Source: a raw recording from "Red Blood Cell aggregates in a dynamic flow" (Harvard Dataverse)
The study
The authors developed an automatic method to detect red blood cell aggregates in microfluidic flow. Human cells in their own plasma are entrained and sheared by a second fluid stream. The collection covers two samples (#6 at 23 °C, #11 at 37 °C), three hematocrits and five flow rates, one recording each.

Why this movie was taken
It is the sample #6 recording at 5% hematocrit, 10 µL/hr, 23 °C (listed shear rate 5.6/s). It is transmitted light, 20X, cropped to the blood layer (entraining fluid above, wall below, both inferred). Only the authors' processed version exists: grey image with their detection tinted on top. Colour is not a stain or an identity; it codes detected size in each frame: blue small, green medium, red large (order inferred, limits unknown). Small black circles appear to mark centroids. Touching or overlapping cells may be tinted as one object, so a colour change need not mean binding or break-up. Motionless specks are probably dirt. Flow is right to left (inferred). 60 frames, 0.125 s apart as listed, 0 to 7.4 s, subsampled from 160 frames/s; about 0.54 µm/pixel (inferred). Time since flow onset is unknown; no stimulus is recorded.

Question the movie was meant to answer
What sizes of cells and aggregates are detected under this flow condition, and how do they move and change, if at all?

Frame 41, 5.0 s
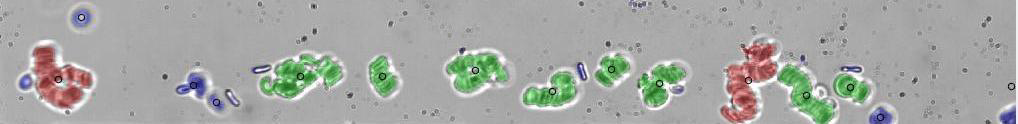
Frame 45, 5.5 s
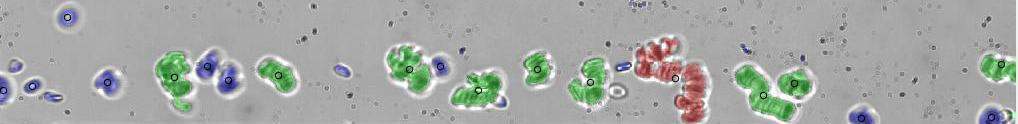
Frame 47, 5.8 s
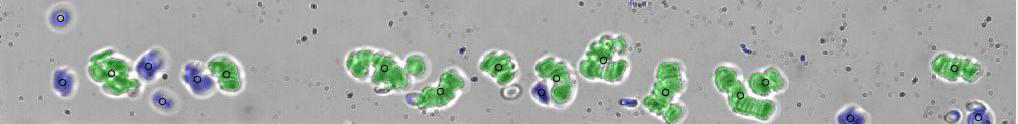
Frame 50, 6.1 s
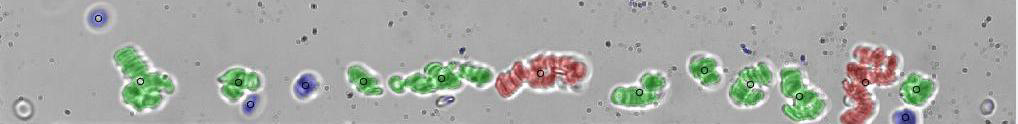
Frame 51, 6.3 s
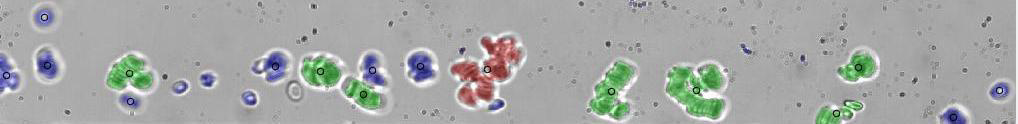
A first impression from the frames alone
One encounter in view lasts: a clump joins a rouleau and the pair bends, closes a loop and reopens together for about 2 s. Seen: at 5.0 s the clump and rouleau are separate, with centroids about 23 µm apart. They close at roughly 15 µm/s, touch by about 5.5 s, are counted together by 6.0 s, and remain joined to 7.4 s while the form passes from C to closed loop to slanted chain. At the approach speed the clump would have moved about 25 to 30 µm past the rouleau by the end; instead it stays at its upper end. Other well-followed encounters end in separation at unchanged speed. Inference: this is the strongest candidate for real aggregation in view, and it qualifies the summary's statement that lasting growth is not shown. Stacking with banding intact and a flexible joint is what weak plasma-mediated adhesion would produce. Overlap remains possible, and the ends again move at different speeds (about 90 and 60 µm/s) at 7.4 s.

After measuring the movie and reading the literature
A red-cell clump meets a stack mid-flow
In one encounter, a clump of red blood cells catches a stack and the two travel in apparent contact for about 1.5 seconds, but the movie stops before it can be seen whether they stick, and an earlier clump that met the same stack in a similar way came off.

Red cells in plasma stack into rouleaux that shear can bring together and pull apart. The first reader proposed that one late encounter is a real joining. The deciding test, resistance to separation, cannot be run: the movie ends first. There is also no non-aggregating control and no depth information.

Seen: at frame 41 a clump follows a slanted rouleau with clear space between; the outline becomes a C, a closed loop and a slanted chain at frame 60. Frame 50 is a misplaced near-copy of frame 36. Images bridge at frames 48-49, so apparent contact lasts about 1.5 s, not 2 s.

The clump is not arrested. Across 15 tracker settings its speed is 62.6 µm/s before contact, then 65.8 and 70.4. Its lobe moves from 36 px behind the rouleau's upper end to slightly ahead, and the distance from lobe to lower end stretches from 18 to 29 µm, though late tracking is uncertain.

Some measurements speak the other way. The clump rose into faster, quickening flow, so relative to the fitted profile it fell from 0.80 to 0.71. The rouleau's lower end rose from 43 to 57-59 µm/s, more than the drift of two separate cells. The partners therefore probably influence each other, but pushing would do this as well as sticking.

The movie contains one comparison. The same rouleau met an earlier clump at frame 33; they shared one tint through frame 40, went through push, rotation and stretch, and parted at frame 41. That clump also fell relative to the profile, 0.80 to 0.75-0.77. So 1 of 1 earlier encounter of this rouleau ended apart, and the late pair ends at the stage just before that. The late contact is longer (1.5 against 0.9 s), which favours attachment slightly. Yet at a projected shear near 3/s, theory for touching non-sticky spheres allows about 2.5 s for half a turn.

In the 7.5 µL/hr movie one pair of stacks stays merged in outline for over 2 s while closing from 41 to 14 µm, so a merged outline is not a locked joint. The other two movies opened were not informative.

The linked paper was not accessible. The group's companion paper reports that aggregates form and break under shear, without systematic study, and overlap in a 60 µm deep channel viewed with 4 µm depth of field. Projection could by itself merge the outlines.

Untested: cause, adhesion, fate. An ordinary shear encounter, cut off by the end of the record, is favoured (65%); flexible adhesion remains possible (25%). Nothing here extends beyond this one pair.

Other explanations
Flexible plasma-mediated attachment: about 25%. For: coupling of speeds, continuous dark and banded material between clump and upper arm from frame 53, unbroken outline through loop and reopening, autologous plasma. Against: lobe slides relative to the arm and the pair lengthens; a like encounter of the same rouleau ended in separation; no stretching test.

Pure overlap at different depths, no touch: about 10%. For: companion paper gives a 60 µm deep channel, 4 µm depth of field, and reports overlapping aggregates in different planes. Against: the rouleau's speed change and bending at contact.

Detector artefact: 'counted together' is not evidence of joining, since the earlier pair got one tint and then separated.

Spliced frames creating the event: rejected; frame 50 is the only misplaced one in frames 41-60.

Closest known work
Nearest opened: PMC6053157 (opened in passages). Same: same group, two-fluid PDMS channel, 160 frames/s, same range of flow rates; states that aggregates form and break apart under shear and overlap in depth. Differs: no encounter followed in time, sample #11 shown. Left as new: only the track of one pair, whose outcome is unknown.
PMC5554189 (opened only for flow-related passages): rouleau contact shapes in quasi-static conditions; says that flow remains to be examined.
PMC5355999 (not opened; abstract): aggregate distribution in a bifurcation.
PMC8113559 (not opened; abstract): 2D simulation of aggregation in pulsatile flow.

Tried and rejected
My earlier wording that the clump is 'never slowed' was narrowed: absolute speed is kept, but it lags the local flow more after contact. Segmentation centroids jump when outlines merge, so patches were tracked instead. Flow profile is coarse: a linear fit, includes aggregates, residual about 2 px/frame (8 µm/s), mixes depths, and is extrapolated above y=58; the out-of-focus top cell does not follow it at all. The early clump's frames 41-45 and the bottom cell in frames 31-36 vary with tracker settings. Searches for single-encounter lifetimes of rouleaux in shear found no direct match. Projection can produce a merged outline without contact; the overlay tint and halos hide the interface; 8 frames/s subsampling hides the moment of contact.

